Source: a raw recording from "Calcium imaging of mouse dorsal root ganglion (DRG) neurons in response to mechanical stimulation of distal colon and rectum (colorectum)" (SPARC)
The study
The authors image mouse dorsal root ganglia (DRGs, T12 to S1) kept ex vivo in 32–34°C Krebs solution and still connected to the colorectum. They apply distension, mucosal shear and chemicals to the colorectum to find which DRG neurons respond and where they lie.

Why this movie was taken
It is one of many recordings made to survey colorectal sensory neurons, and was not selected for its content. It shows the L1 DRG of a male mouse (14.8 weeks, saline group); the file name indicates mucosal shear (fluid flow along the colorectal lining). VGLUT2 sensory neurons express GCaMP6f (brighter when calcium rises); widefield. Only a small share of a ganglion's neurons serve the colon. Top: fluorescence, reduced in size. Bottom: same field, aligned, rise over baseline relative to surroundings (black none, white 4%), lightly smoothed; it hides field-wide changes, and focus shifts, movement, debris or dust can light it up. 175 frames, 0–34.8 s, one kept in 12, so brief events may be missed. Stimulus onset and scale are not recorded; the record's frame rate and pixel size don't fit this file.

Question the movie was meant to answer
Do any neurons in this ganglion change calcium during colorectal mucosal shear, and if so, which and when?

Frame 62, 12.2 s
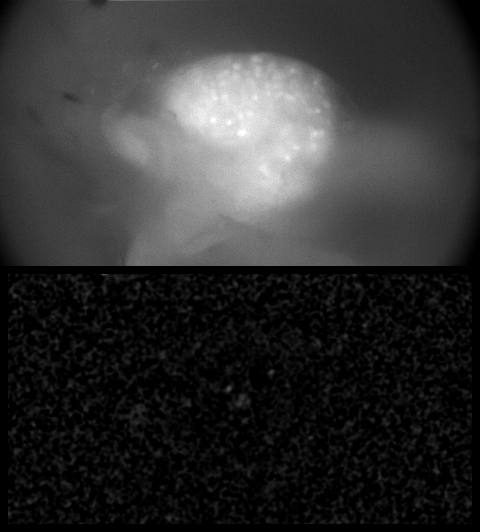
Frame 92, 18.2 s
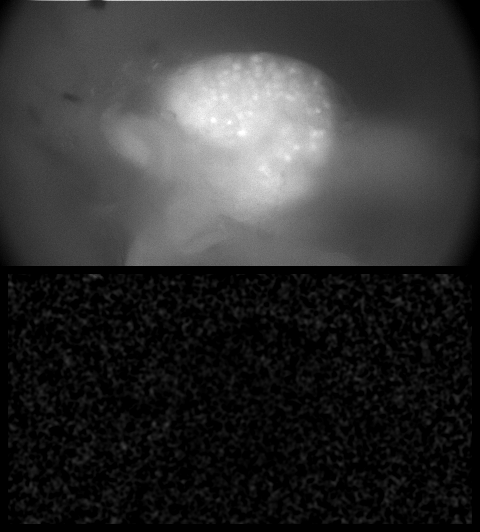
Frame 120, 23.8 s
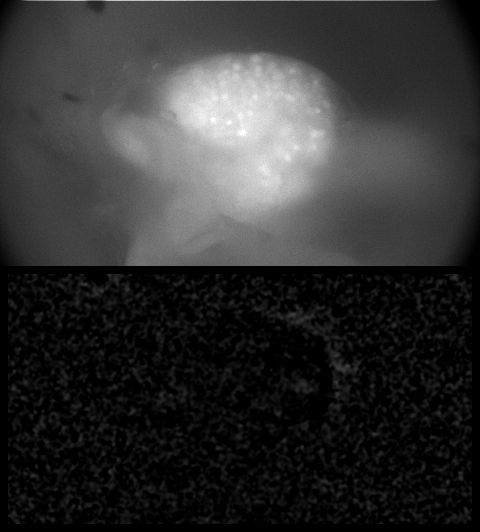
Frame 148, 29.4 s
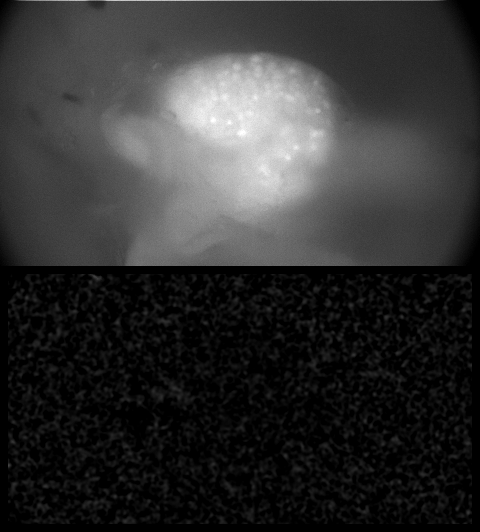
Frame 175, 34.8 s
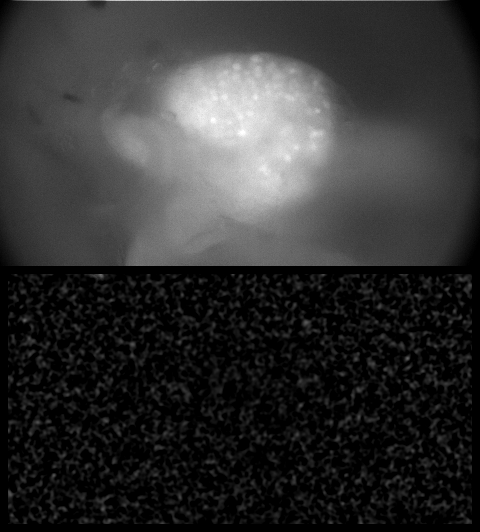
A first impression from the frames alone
One bright neuron loses signal selectively after the shaking stops. Frames and earlier notes: this soma dims steadily from about 30 s to the end while equally bright neighbours hold; the rise map cannot show falls. Inference: a neuron with sustained calcium goes quiet and clears it, an off-going response that a survey of increases only would miss. The order (shaking ends at 27.4 s, dimming starts two to three seconds later) allows a drop in tonic drive when flow stops, but slow clearance of an older load, or a local loss of focus in a cell at the surface, could look the same. Clipping earlier in the recording may hide when the fall really began.

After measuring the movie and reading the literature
Stretch-responsive gut neuron caught dimming from a high
One sensory neuron loses about half of its extra calcium glow at the end of a gut-flow recording, and another movie of the same ganglion shows that it is not naturally bright: it is dark at rest, lights up during gut stretching, and was already strongly lit when the flow recording began.

First, what could not be tested: whether the end of flow caused this. Stimulus times are not recorded, there is one event, and the only other shear movie with a clear end of motion shows no such fall.

The dimming itself is real: 1 of 81 detected cells drops from about 19 to 9 grey levels above its surroundings, while the other 80 change by -0.04 +/- 0.31. The cell centre is clipped early, but pixels that never clip lose the same half of their excess. Width, position and sharpness do not explain it. It is visible in single deposited frames, so averaging did not make it. The fall begins at 28.3-28.9 s, about one second after the tissue stops oscillating.

The surprise is in the other recording of the same ganglion, made during probable stepped distension. There this "resting-bright" neuron is invisible at rest, lights up at about 14.4 s, peaks at 20-24 s and comes back near rest. It is therefore a distension-responsive neuron, probably a colorectal afferent, and in the shear movie it is already about twice as bright as its distension peak at frame 1. Analysis normalised to the start of this file would call it silent or falling.

How the state ends is inferred. The nearly linear decline would need a time constant of 7.5 s or more, against 2.4 s for the same cell after distension and recovery in 1-2 s in the source papers. That suggests firing that winds down, but another cell here decays over 4.9 s, and saturation or a large load could do the same.

A check made after the first draft went against an off response. In the distension movie a different cell starts on a plateau, loses half its signal at 6-13 s during the stimulus steps, and stays low; a third falls in both movies. All 5 other movies contain falling spots (2-20 each). Slow falls are thus not special to shear offset, and I lowered that reading to about 15%.

The nearest paper opened, PMC11017743, uses lidocaine to show that active DRG neurons hide a lower true baseline. The source paper scores rises over pre-stimulus intensity; I found no pre-elevated or falling neuron in the parts read, though its figures could not be seen. What is left is a new instance of a known kind, in one neuron, and a practical warning about baselines.

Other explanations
1. Off-going response to the end of flow (first reader): for, onset about 1 s after motion stops. Against: 1 event, chosen after the fact; 0 of 1 testable other shear movie; the state precedes clear motion (9-11 s), although flow may precede visible motion; two other cells of this ganglion make similar falls not tied to shear offset: (248,134) in the distension movie and (270,106) in both movies. The needed test, repeated flow cycles with recorded onsets, cannot be run. About 15%.
2. Self-terminating discharge or afterdischarge, coinciding with flow offset: for, as above. Against, firing was never measured. About 45%.
3. Slow clearance of an older load without ongoing firing: a plateau of 28 s then a break fits poorly, but indicator saturation could hide early decay. The distension file is not a simple source, as the cell is near rest when it ends (file order inferred from numbering). About 30%.
4. Local focus loss: unchanged width, centroid, sharpness and neighbours argue against; no calcium-insensitive reference channel exists to exclude it. About 4%.
5. Bleaching, clipping or display: about 2%.
6. A different cell in the two movies: position agrees within a pixel after a 0.5 px alignment. About 4%.

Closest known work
Nearest: PMC11017743 (opened by passages): lidocaine silences spontaneously active L4 DRG neurons and reveals their true lower calcium baseline. Same logic of a fall exposing hidden activity; differs in inflamed paw, GCaMP6s and a drug-caused fall. PMC7991386 (opened): same group, preparation and stimuli; reports rises only. PMC6513768 (opened by passages): same stimuli in L5-S1; baseline rises by summation above 0.5 Hz and recovers in 1-2 s; no falling or pre-elevated cell found there. PMC7272120 (opened by passages): warming suppresses ongoing cool-driven C-fibre firing; thermal, cutaneous, electrical recording. PMC5898788 (abstract only): GCaMP6s responses with exponential decay. Left as new: only this instance, a distension-responsive colorectal-type neuron pre-elevated and then recovering in a shear record. Searches on afterdischarge and off responses gave nothing closer.

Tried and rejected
Drift, defocus, clipping, bleaching, repeated frames and display scaling as causes of the fall. Projection or averaging: the fall is in the deposited top panel, single frames, and needs no rise map. The excerpt (1 frame in 12, 34.8 s) cannot create a 6 s fall, but it hides single spikes and what came before and after. A constitutively bright cell: rejected. Repeat after motion stops in other shear movies: not found, while the same scan finds other falls. Lag of 2-3 s: nearer 1 s. Pressure class not assigned, as step values are not recorded.

